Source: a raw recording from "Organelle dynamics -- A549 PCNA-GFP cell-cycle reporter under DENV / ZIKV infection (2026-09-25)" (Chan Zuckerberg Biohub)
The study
Live A549 human lung adenocarcinoma cells, endogenously tagged with PCNA-GFP, were left uninfected or infected with Dengue or Zika virus at MOI 5 (70,000 cells seeded per well) and imaged on the mantis correlative label-free and light-sheet microscope. The collection follows organelle and cell-cycle markers under infection; this marker was filmed in 33 fields per condition.

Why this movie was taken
It is one field of the uninfected control, well C2; nobody chose it for what it shows. Left panel: fluorescence, white = PCNA, a DNA replication protein used as an S-phase (replication-focus) reporter. Right panel: label-free phase of the same field, one plane. 91 frames, 30 min apart, from 3 h to 48 h after the other wells were infected; this well received no virus. 0.227 µm per pixel. Fluorescence is a projection that may not span the cells' whole depth, reduced in size, gamma 0.55, with fixed contrast; the brightest parts can saturate. Bleaching, drift and focus are not corrected. Fields of one well can overlap, so they are not independent replicates. The record does not say what fraction of cells carries the tag.

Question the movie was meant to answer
Without virus, how do PCNA signal, cell-cycle state and cell appearance behave over these 45 h, as a baseline for the infected wells?

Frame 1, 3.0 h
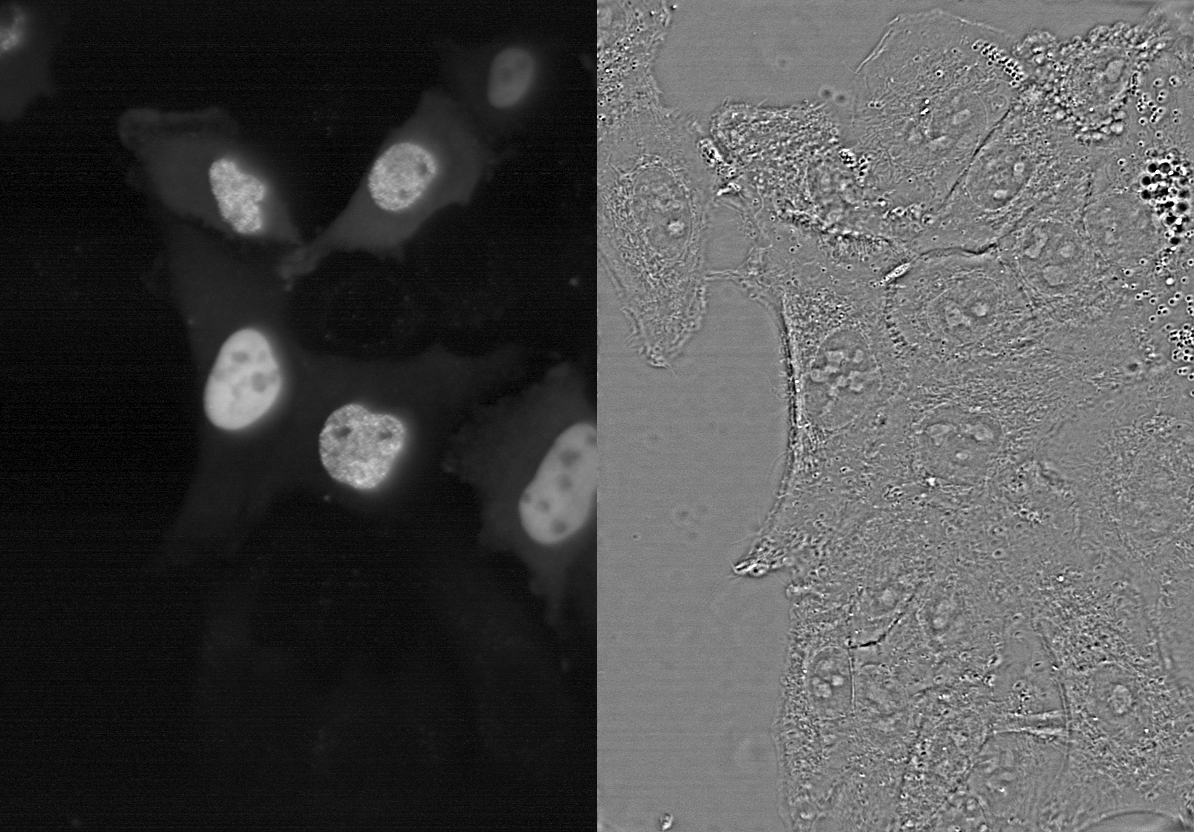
These A549 cells form an epithelial patch that borders bare substrate, and their cell cycle is being read through PCNA. PCNA is a ring-shaped clamp that is loaded onto DNA and holds polymerases there during replication. From other work, PCNA is uniform in the nucleus in G1 and G2, and in S phase it gathers into replication foci that start small and grow larger and brighter toward the end of S (PMC5464964). Because this well received no virus, it shows how often cells replicate, divide or die on their own, for comparison with Dengue and Zika wells.

At 3 h the tagged cells are out of step with one another. Three nuclei in full view, two in the upper cells and one lower in the patch, are packed with PCNA grains and are replicating DNA, probably in early to mid S phase. The large nucleus near the free edge and the one at the far side are smooth, with dark nucleoli, so they are outside S phase. Their size and brightness hint at G2, but one frame cannot exclude G1. Faint cytoplasmic signal is probably unbound PCNA.

Phase shows many more nuclei than fluoresce, so most neighbours carry little or no detectable tag and cannot be staged. The sheet looks mostly flat and spread, although a few cells hold clusters of round, dense droplets or vacuoles. One upper cell is ringed by bleb-like bodies, perhaps stressed; its small nucleus carries weak, smooth PCNA, so it too is outside S phase.

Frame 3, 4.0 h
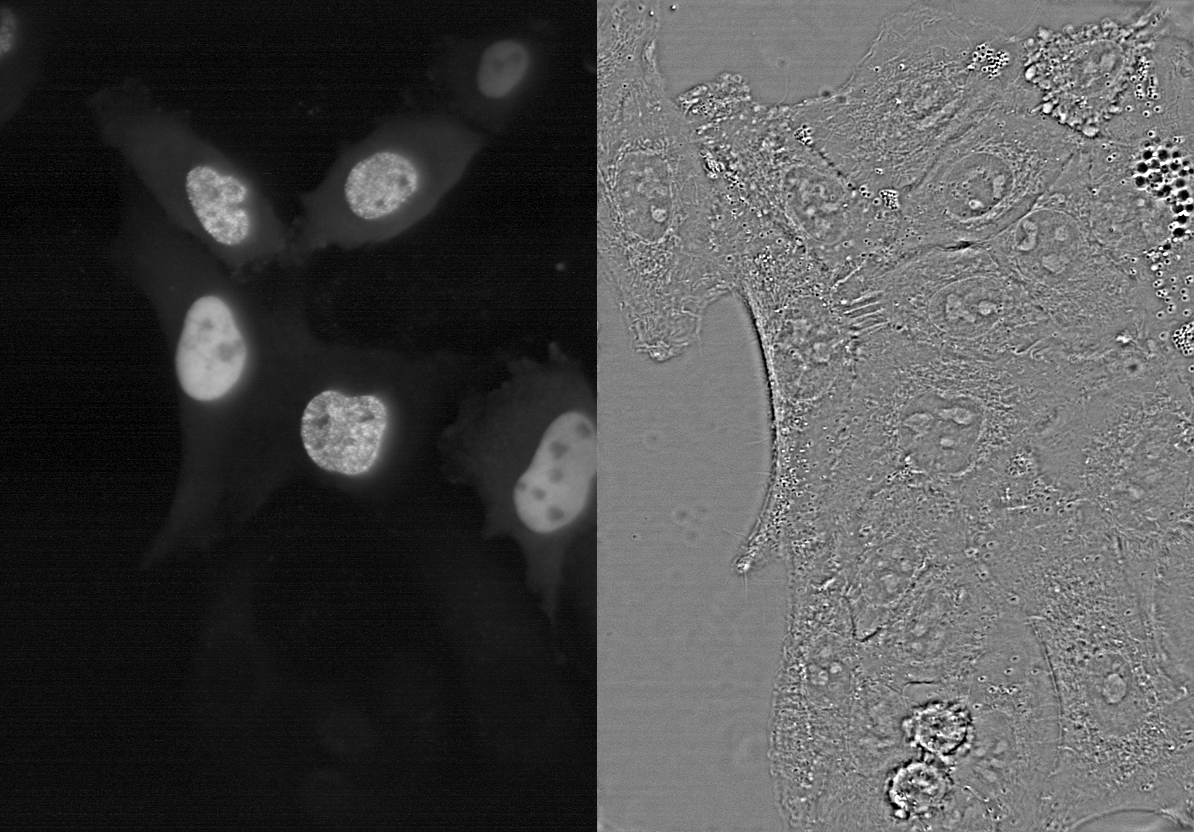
An untagged or barely tagged cell low in the patch has very probably just divided. By 3.5 h it had pulled in its margins and thickened, with a strand still tethering it to a neighbour. By 4.0 h two small, rounded, rough-edged bodies lie touching in its place, as expected of daughters around cytokinesis. Mitotic rounding comes from cortical actomyosin tension plus osmotic swelling, along with loosened adhesions. Chromosome segregation fell between frames, so shrinkage during death is not excluded; respreading would settle it.

The tagged cells hold their cycle positions. The three replicating nuclei still carry many PCNA foci, fitting an S phase lasting hours, and the lower one perhaps looks slightly coarser, too little to call late S. The two large nuclei stay smooth; the far one's brief dimming at 3.5 h recovers, so it is probably focus or illumination, not PCNA loss. The upper tagged cell at the gap flattens and elongates toward its neighbour, showing active motility.

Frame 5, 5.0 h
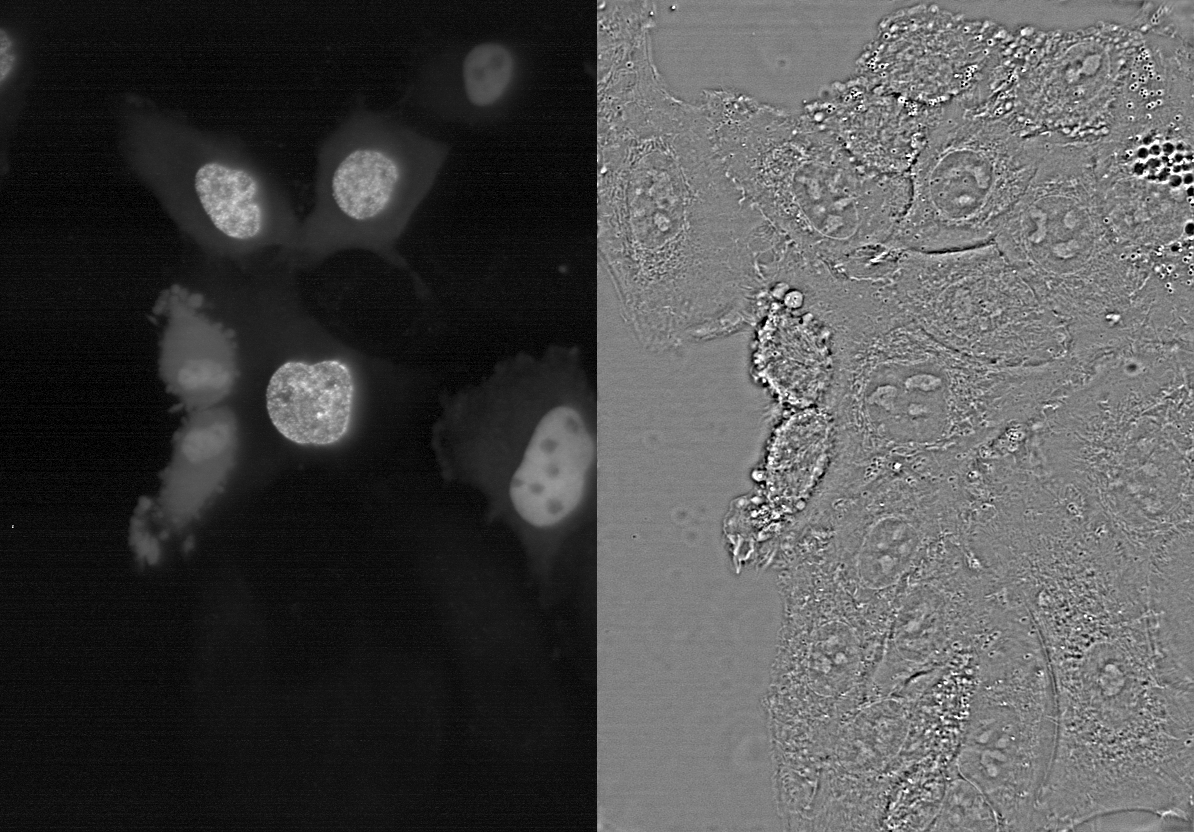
The smooth-nucleus cell at the free edge has divided, so it was in G2 at 3 h. By 4.5 h it had rounded up and PCNA filled the whole cell, because nuclear envelope breakdown released it. The fainter signal is largely dilution, not evidence of degradation. A narrow PCNA-poor bar across the middle is the metaphase plate seen edge-on, as the condensed chromosomes exclude unbound PCNA. By 5.0 h two blebbing daughters are spreading, and PCNA is already richer in each new nucleus, fitting re-formed envelopes and nuclear import.

An untagged cell at the upper edge rounded over retraction fibres at 4.5 h and became two rough-edged cells by 5.0 h. The lower pair is elongating and respreading, which favours division over death. Since new daughters bleb this way, the bleb-ringed upper cell may have been recently postmitotic rather than stressed.

The lower replicating nucleus now has brighter peripheral and internal PCNA clusters, suggesting mid-S heterochromatin replication; the other two remain finely granular.

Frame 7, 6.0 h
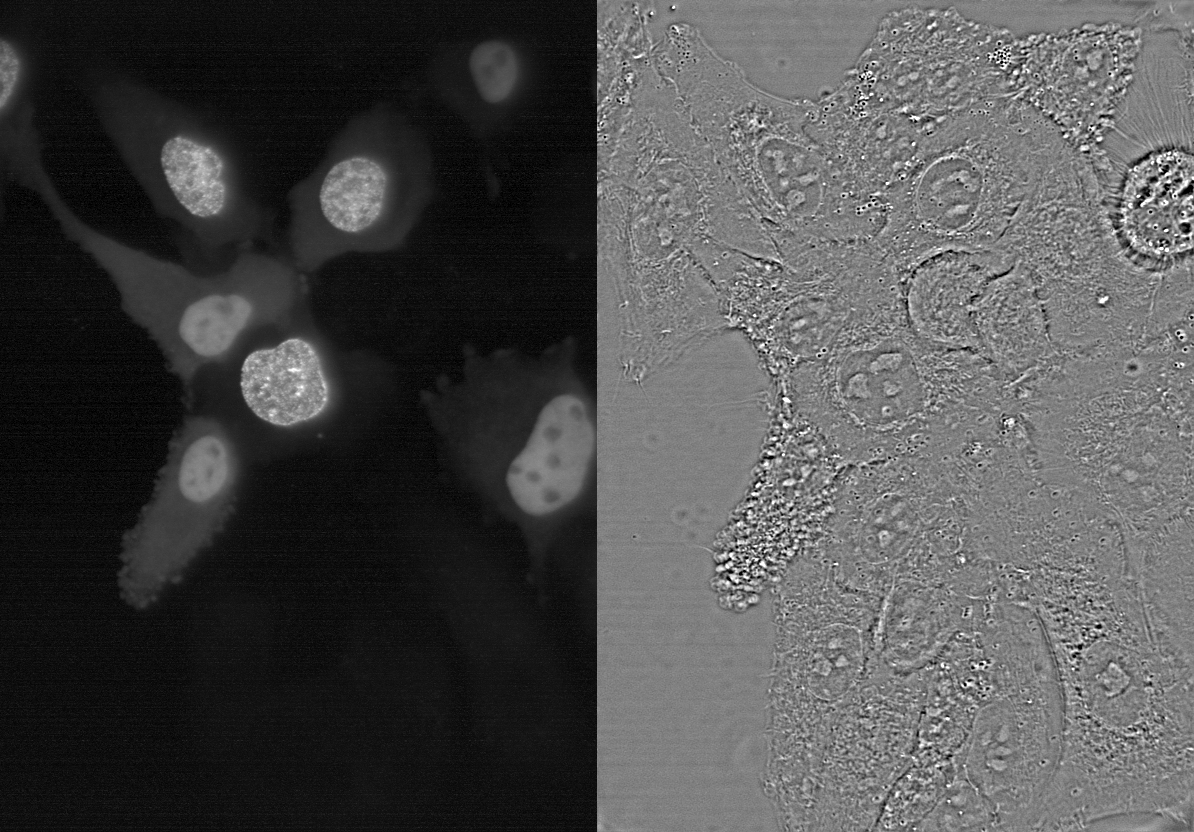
The divided edge cell's daughters are entering G1. PCNA is increasingly concentrated in their smooth nuclei and shadowed by re-forming nucleoli, as expected if re-formed envelopes keep importing it while none is loaded into visible replication foci. The sisters now behave differently: the upper one spreads fast, sending a long tapering process across the former gap by 5.5 h, while the lower one stays compact and blebby. With neighbours also spreading, the patch has bridged much of that gap, probably through adhesion and protrusion into free space.

An untagged cell beside the lower replicating nucleus, flat at 5.0 h, rounded by 5.5 h and is a closely apposed pair by 6.0 h, so it very probably divided. At the far side, a vacuole-laden cell has rounded over retraction fibres; mitotic entry is likely, but unproven. The upper-edge pair has flattened, supporting division.

In the lower replicating nucleus, PCNA foci are brighter and more clustered, consistent with progress through mid S; the two upper nuclei remain finely granular.

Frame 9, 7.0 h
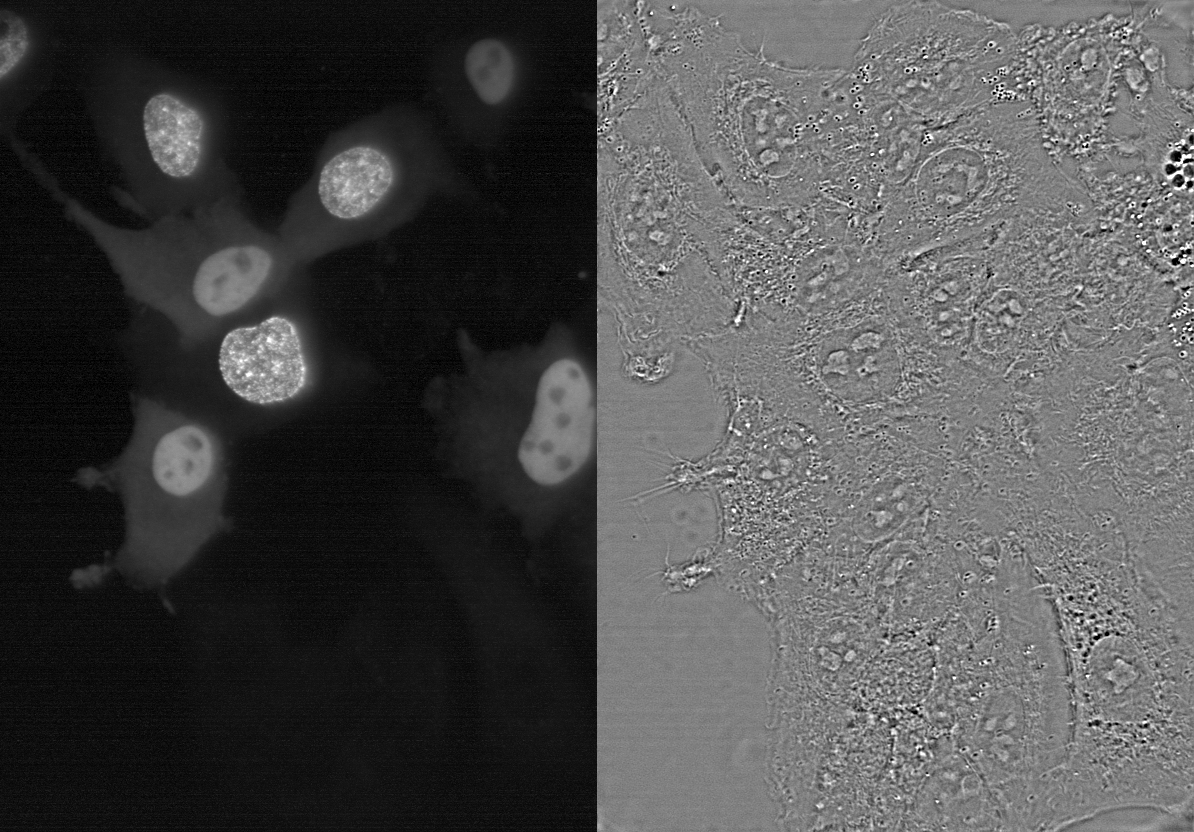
The lower sister of the divided edge cell has now caught up in early G1. It kept its blebs through 6.5 h, then flattened by 7.0 h, its nucleus enlarging and staying smooth. Its margin became thin and concave between blebby tips and fine fibres, so adhesion and protrusion probably now outweigh cortical contraction. The upper sister's nucleus is also smooth and larger, consistent with chromatin decondensation and import.

The untagged pair beside the lower replicating cell now shows two flat nuclei with re-formed nucleoli, confirming division. The vacuole-laden cell was blebbing at 6.5 h and has lost its round shape. Its flat neighbour, whose nucleus had lost its outline by 6.0 h, contracted at 6.5 h into a smooth body over retraction fibres and was flat again by 7.0 h. That cell holds no vacuoles and does not bleb, so it was more likely in its own mitosis than a daughter of the vacuole-laden cell, although a brief contraction is possible.

PCNA foci remain abundant and bright in the lower replicating nucleus. Both upper nuclei look slightly coarser, hinting at progress toward mid S, though focus may contribute. The far nucleus stays smooth without entering mitosis, leaving G1 or G2 open.

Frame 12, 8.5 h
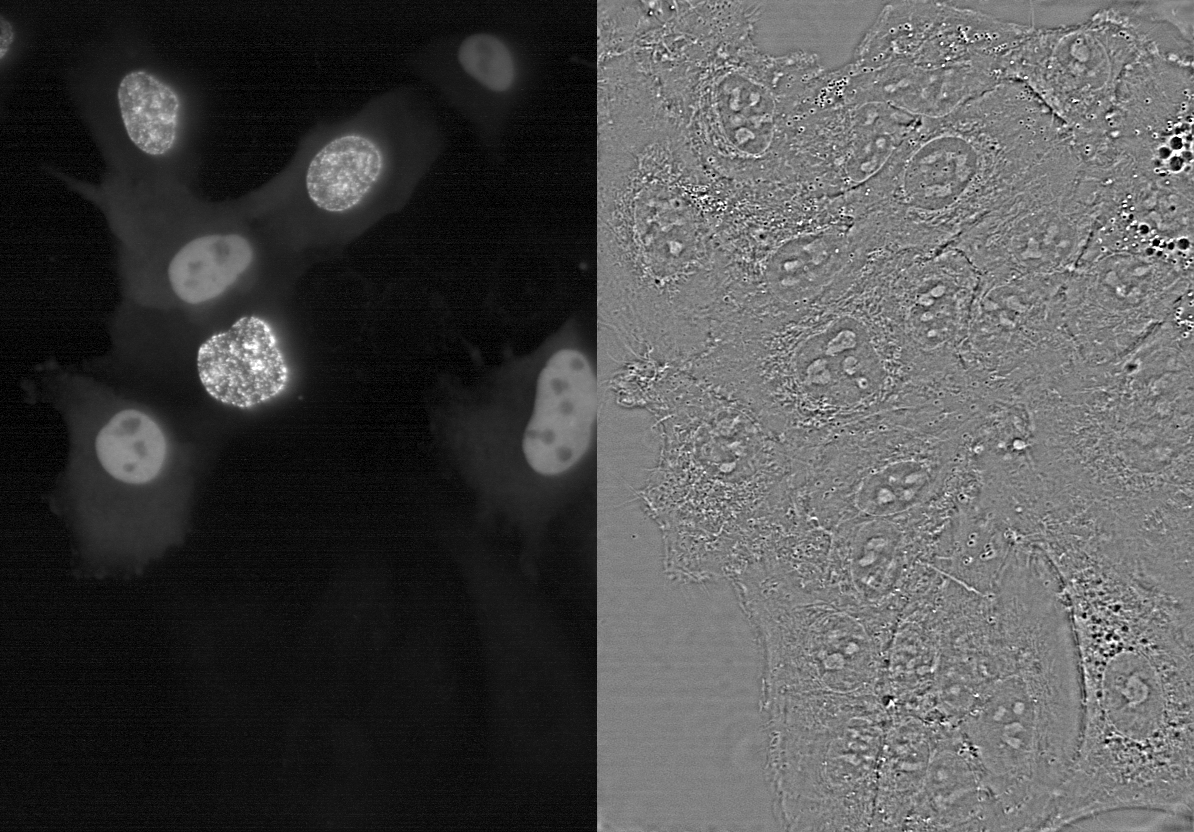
The lower replicating cell is moving through mid S, probably toward late S. Its PCNA foci become more discrete and stand out from a darker nucleoplasm, with a beaded nuclear rim and large internal clusters, as expected when replication shifts to peripheral and perinucleolar heterochromatin. The two upper replicating nuclei trail behind: fine grains are giving way to patches and a faint rim, now strengthening the case for mid S.

The lower sister of the divided edge cell has gone from clinging to spreading. At 7.5 h its free margin hung in arcs between anchored tips; by 8.5 h those arcs had filled with flat lamella and the patch had advanced, probably by actin-driven protrusion. Its nucleus grew rounder and larger. Both sisters' nuclei remain smooth, fitting G1.

The bleb-ringed upper cell kept its fringe to 8.0 h and shows little of it at 8.5 h. One frame cannot tell lasting flattening from a brief pause in blebbing or a change of focus, but the cell stays attached, with an intact nucleus and nucleolus, so nothing yet points to death. The far nucleus still stays smooth without dividing, making G1 more plausible, though prolonged G2 remains possible.

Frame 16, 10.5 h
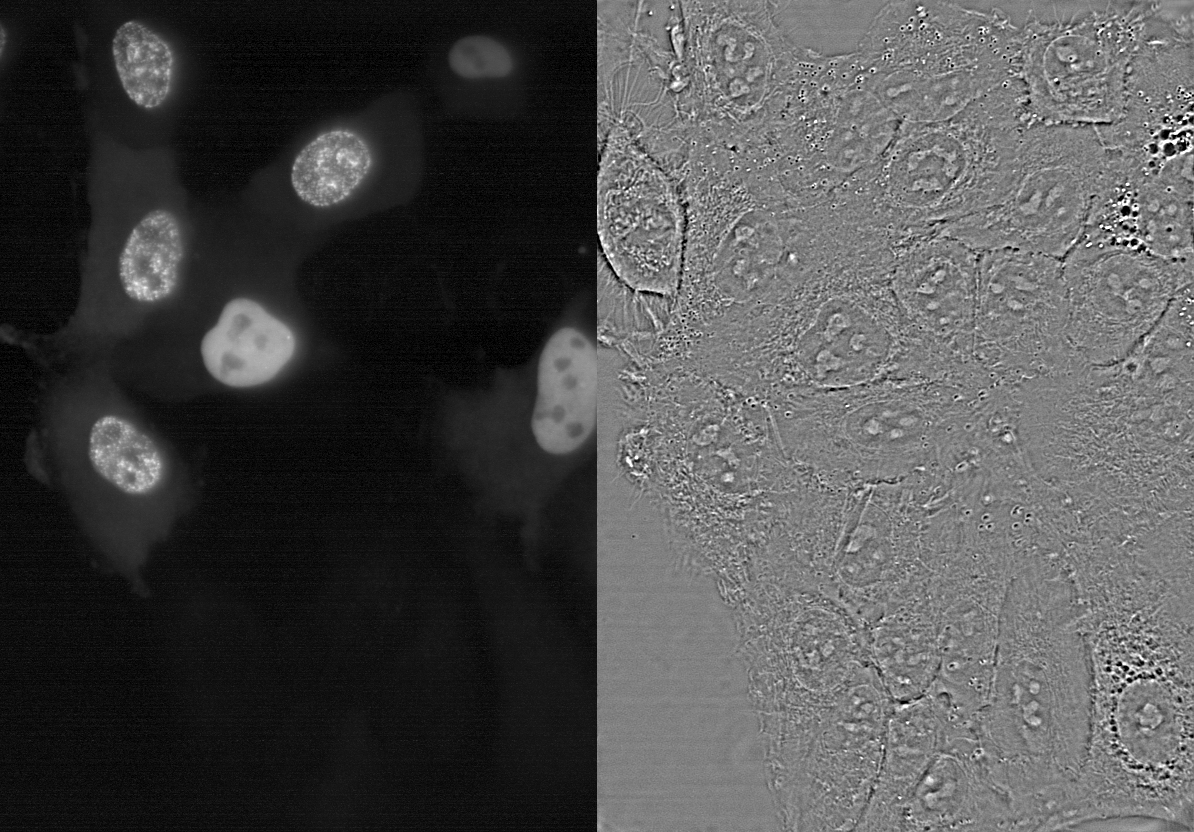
The lower replicating cell finished S phase, while both sisters of the divided edge cell started theirs. In the lower nucleus, PCNA gathered into coarse, bright clusters by 9.5 h, leaving only a few scattered and rim spots by 10.0 h, a late-S pattern. By 10.5 h it is almost entirely smooth around dark nucleoli, so the cell is entering G2. The nucleus stays bright, so PCNA was probably unloaded as the last heterochromatin was copied rather than destroyed. Its S phase lasted at least 7 h.

Both sisters were essentially smooth until 9.5 h and carried many foci by 10.0 h. Their G1 lasted about 5 h, and their close timing suggests inherited readiness for S entry, despite their different spreading rates. The two upper nuclei remain in mid S.

The far nucleus has outlasted that G1 and resembles the new G2 nucleus, weakening my earlier lean toward G1. At the patch edge, an untagged cell has contracted over retraction fibres, possibly entering mitosis.

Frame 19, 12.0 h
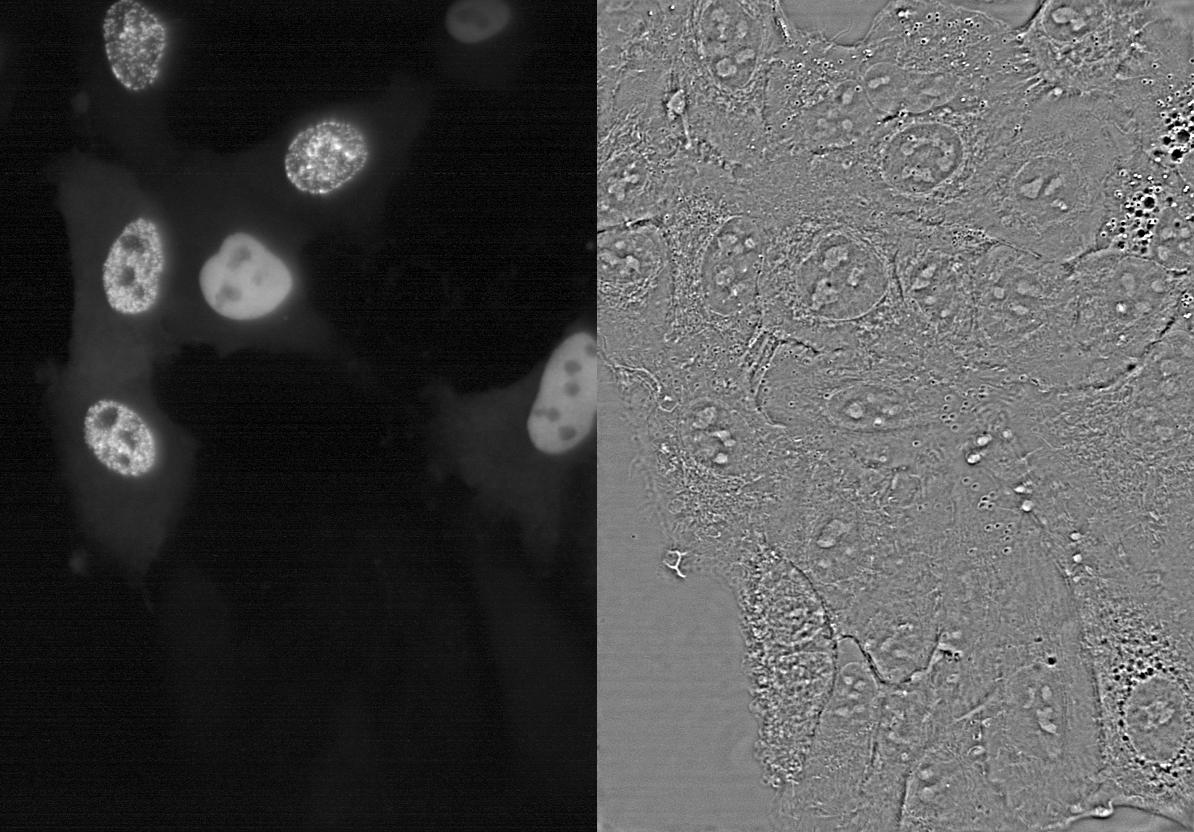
Two more cells at the patch margin have very probably divided. The lower one, flat at 10.5 h, contracted to a spindle over retraction fibres by 11.0 h, formed two round, blebbing daughters by 11.5 h and was already respreading by 12.0 h. Faint, diffuse signal appeared with the paired bodies, so this cell may carry a little PCNA that rounding concentrated, although autofluorescence is possible. The edge cell flagged at 10.5 h has been replaced by two flat cells with nuclei, supporting mitosis over death.

Both sisters are well into early S: dense PCNA grains fill their nuclei and leave the nucleoli increasingly distinct. The upper replicating nuclei are further along, with more discrete foci and, in the one nearer the patch interior, a beaded rim and larger internal clusters. They are moving from mid toward late S after at least 9 h of replication.

The lower nucleus has lost its last PCNA specks and stays smooth, supporting G2. The far nucleus is unchanged, its stage unresolved.

